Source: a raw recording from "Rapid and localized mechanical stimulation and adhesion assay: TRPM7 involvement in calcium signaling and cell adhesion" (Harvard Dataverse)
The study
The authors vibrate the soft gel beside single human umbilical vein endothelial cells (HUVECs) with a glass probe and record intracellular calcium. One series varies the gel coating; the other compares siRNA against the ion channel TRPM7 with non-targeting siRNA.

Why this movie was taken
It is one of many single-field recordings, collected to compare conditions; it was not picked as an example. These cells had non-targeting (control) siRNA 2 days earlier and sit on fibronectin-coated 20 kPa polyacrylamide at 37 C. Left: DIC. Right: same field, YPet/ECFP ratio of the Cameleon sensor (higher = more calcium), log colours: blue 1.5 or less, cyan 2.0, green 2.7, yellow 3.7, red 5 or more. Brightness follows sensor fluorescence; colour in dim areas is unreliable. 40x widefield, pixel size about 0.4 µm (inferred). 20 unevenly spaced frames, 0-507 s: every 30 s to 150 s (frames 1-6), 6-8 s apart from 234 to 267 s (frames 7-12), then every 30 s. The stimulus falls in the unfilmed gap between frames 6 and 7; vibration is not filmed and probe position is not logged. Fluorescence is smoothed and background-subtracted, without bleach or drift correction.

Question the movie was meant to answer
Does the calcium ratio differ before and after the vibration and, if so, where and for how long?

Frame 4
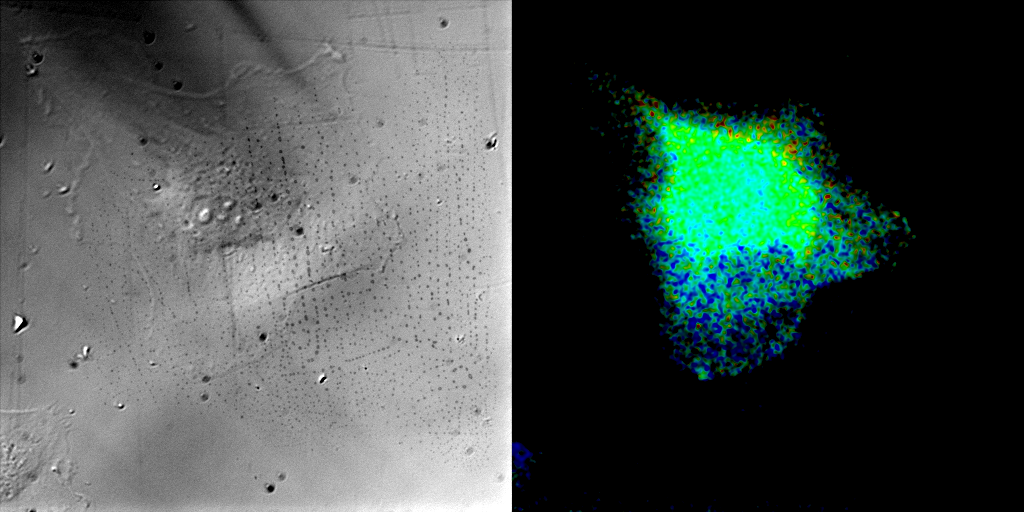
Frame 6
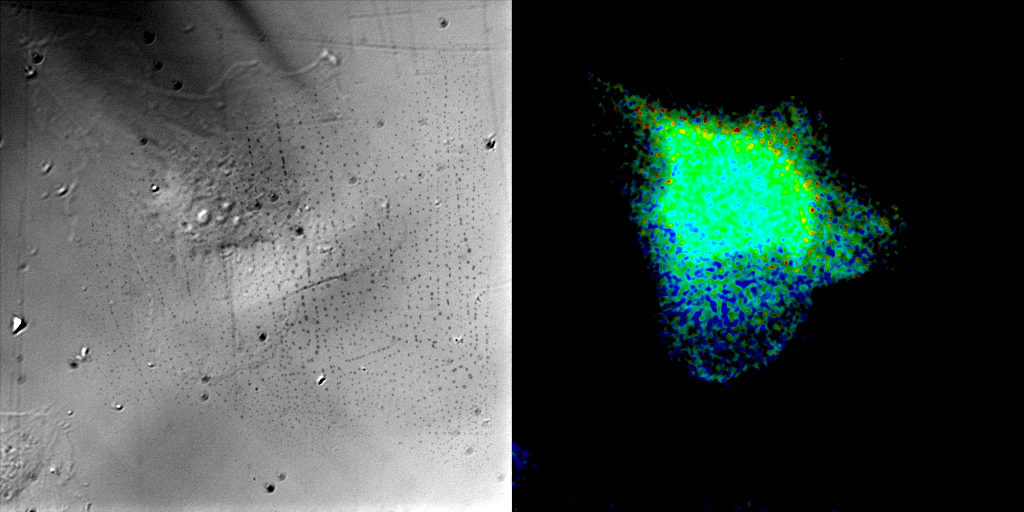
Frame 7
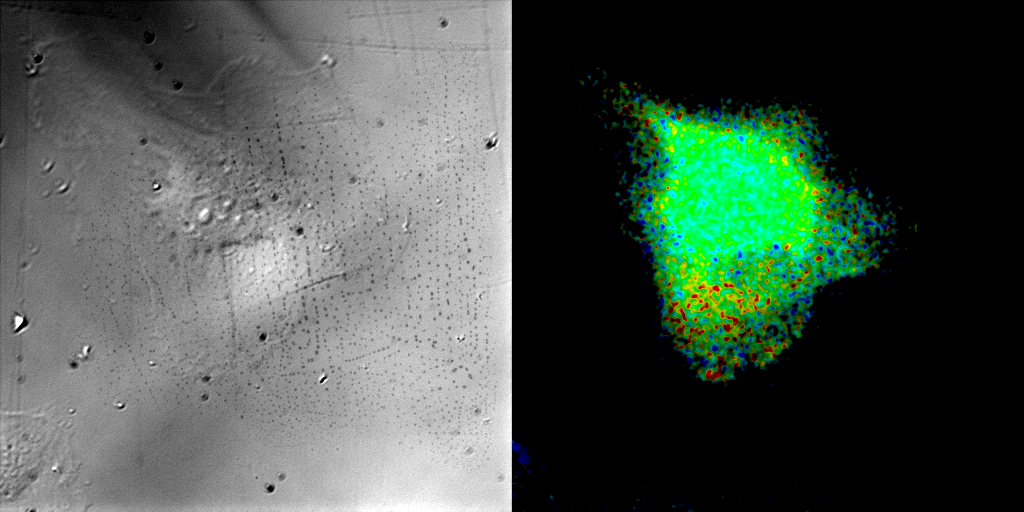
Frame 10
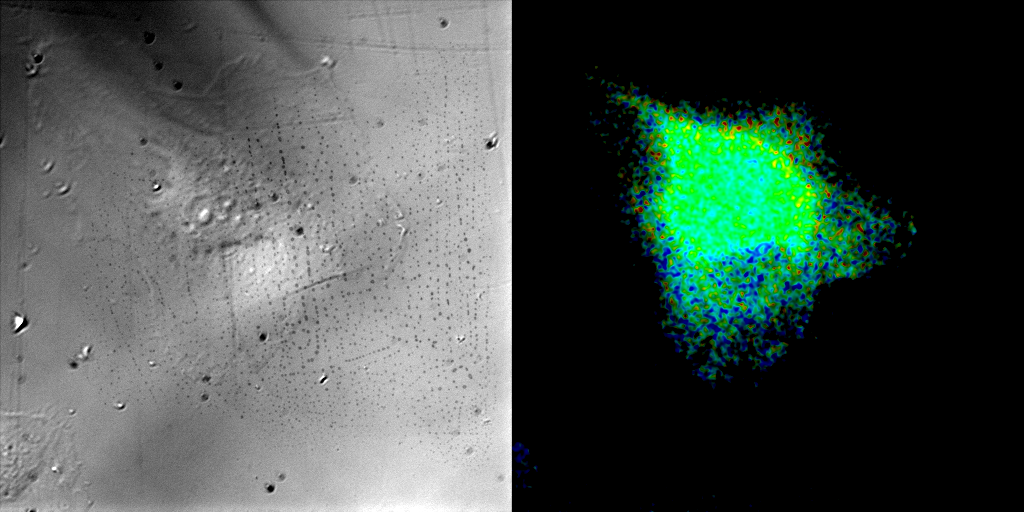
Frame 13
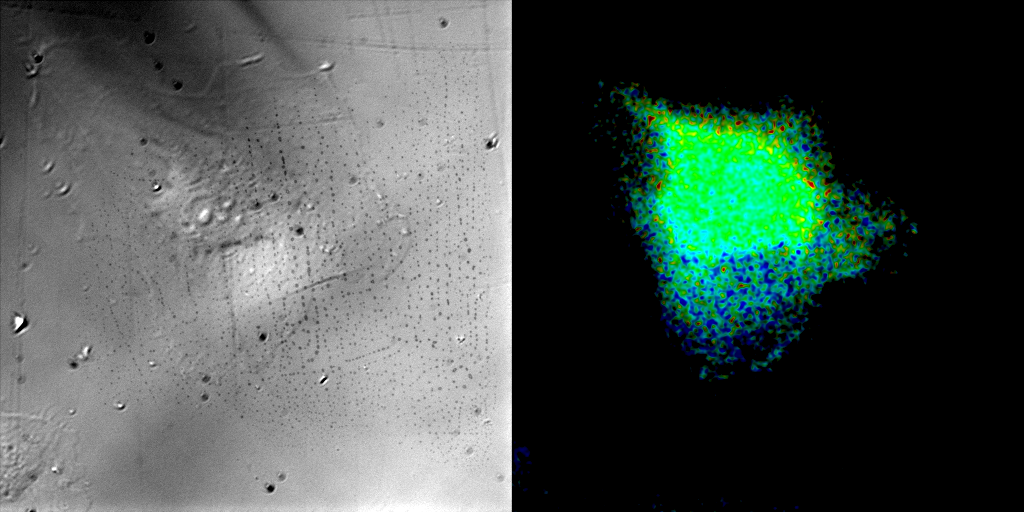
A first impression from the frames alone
One-ended calcium rise after the vibration that barely enters the body. Seen: the lower lamella reads below the body through frame 6. At frame 7 it is the highest-ratio part of the cell, with the rise fading toward the far side of the body. It drops sharply by frame 8 and is nearly back to rest by frame 13. From the notes, the lamella goes from about 1.9 to 2.8, while the body rises 10% near the lamella and 1-3% at the far side. Established: earlier HUVEC work on vibrated gels found mostly global responses, which became mainly local when ER release was blocked. Inference: this cell may have had channel entry with little ER amplification, or the frames may catch the last region to recover from a global rise. The second reading would mean slow clearance in this lamella rather than local entry.

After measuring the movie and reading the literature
Local calcium rise at one cell end
After the gel beside it was vibrated, this blood-vessel cell showed a calcium rise of about 50% in one thin end that mostly faded within half a minute and hardly reached the cell body, a response the source paper already calls typical.

First, what cannot be tested here: the stimulus was not filmed, the probe is not located, raw channels are missing, and no calcium-removal or ER-depletion run exists for this cell. Its cause is inferred.

What is seen, in one cell: at the first frame after the vibration, calcium is high at one end and hardly raised elsewhere. The lower lobe goes from a ratio of 1.94 to 51% above baseline, against a frame-to-frame SD of about 2%. The rise grades from up to 68% in the lobe to 12% at its border, 7-9% in mid body and nothing clear at the far side. It decays with a time constant of about 9 s. A small 2-4% offset persists in the body and may be drift or a slight global rise.

Image processing could alter the amount, because colours clip at ratios 1.5 and 5, but is unlikely to have produced the pattern. Pixels of equal brightness elsewhere rise 5-7%, against 42-49% in the lobe, and large background shifts leave a rise of 51-68%. The difference between ends is ten times the largest found by the same search in pre-stimulus frames. Opposite YPet and ECFP changes remain unproven; at the lobe tip, inferred ECFP does not fall.

Across movies, 4 of 5 others are one-ended at the first post-stimulus frame and one is global. But only 2 of 5 stay local over 11 frames, one of them weakly; another control fills to far/near 0.88 and a TRPM7-siRNA cell to 0.59. So local starts are common here, while a rise that never spreads is clear in this cell and its dish-mate.

Of the first reader's two readings, local entry is the better one. A leftover of a global rise would need the thin lamella to clear more slowly than the thick body, yet it clears in about 10 s, and in the one global cell the thirds fall together. One hot-spot bin there did lag, and the dish-mate's hot end stays high for 18 s, so I leave this rival about 12%. Channel entry with little ER help is borrowed from earlier drug work. A brief membrane wound is also possible; the tip later loses a third or more of its signal, which simple retraction would explain.

The contrast with 'mostly global' responses is misplaced. That 80% comes from the 2011 lateral-vibration device (PMC3203865). The nearest paper is the source itself, PMC4422584, which states that most cells rise near the probe and less farther away. The finding is real, ordinary and already in the source paper; the only addition is a regional decay rate from one cell.

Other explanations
1. Residue of a global rise with slow clearance in the lamella (about 12%).
For: the gap hides the rise, and a fully global response exists in 1 of 5 other cells. In D1-C4 the hot end stays above 100% for 18 s, so some ends do clear slowly or clip at the colour limit.
Against: imaging resumed immediately. The lobe cleared with tau about 9 s, so the thick body would have to clear much faster than the thin lamella. In the global cell D2-C1 the thirds fall together (0.52, 0.39, 0.48 of the first value after 6 s); its hot-spot bin in a check fell more slowly (70 to 51%) than the others, but that bin was chosen on the later frame.
2. Local membrane wounding and resealing (about 15%, overlaps with local entry).
For: nearby strain of about 50%; the lobe tip loses a third or more of its fluorescence by frame 20 in every decoding, and its edge rearranges.
Against: ratio back near baseline in about 60 s, and loss only at the tip, as retraction would give. No dye or leak test exists.
3. Background or dim-area artefact (under 3%): brightness matching and offset tests.
4. Focus or drift (under 3%): steady sharpness; rise is regional and graded.
5. Spontaneous transient (about 5%): none in 6 baseline frames, but 30 s sampling could miss one.

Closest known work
Nearest: PMC4422584 (opened; the source paper). Same cells, sensor, device and movie set; states local responses as the usual outcome. Left over here: the gradient and regional decay in one cell, which adds a number, not a new phenomenon.
PMC3203865 (opened): HUVECs, lateral probe vibration; 80% global and 20% local in untreated controls. Figure 2B and Video S6 describe a rise restricted to areas near the probe. EGTA abolished most responses; thapsigargin, U73122, Gd3+ and ML-7 gave mainly local ones. Same phenomenon, different device, with drugs.
PMC4337650 (opened in passages): laser-tweezer force on human mesenchymal stem cells, separating membrane influx from ER release. Different cell and stimulus.
PMC10161044 and PMC10670313 (abstracts only): endothelial membrane wounding and repair, relevant to rival 2.

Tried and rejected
- Background and dimness artefact: rejected.
- Locating the probe from DIC shadow or debris displacement (a check failed, 22): uninformative; shadows are out of focus, and several particles also move between frames 5 and 6.
- Separating YPet and ECFP: ambiguous because the brightness definition is unknown.
- Hot-spot distance bins: picked on the second post-stimulus frame; it misplaced TRPM7 D1-C1, whose hot end switches (axis 75 then 285 degrees). Replaced by thirds with a pre-stimulus null, where the TRPM7 D2-C6 mask may include a joined neighbour.
- 'Top 15% of pixels' in a check is selected on the frame it measures, so it is not used as evidence.
- Comparing siRNA groups: not attempted; two TRPM7 cells are too few.
- The profile script in a check stopped at frame 20; its remaining tests were redone in a check.

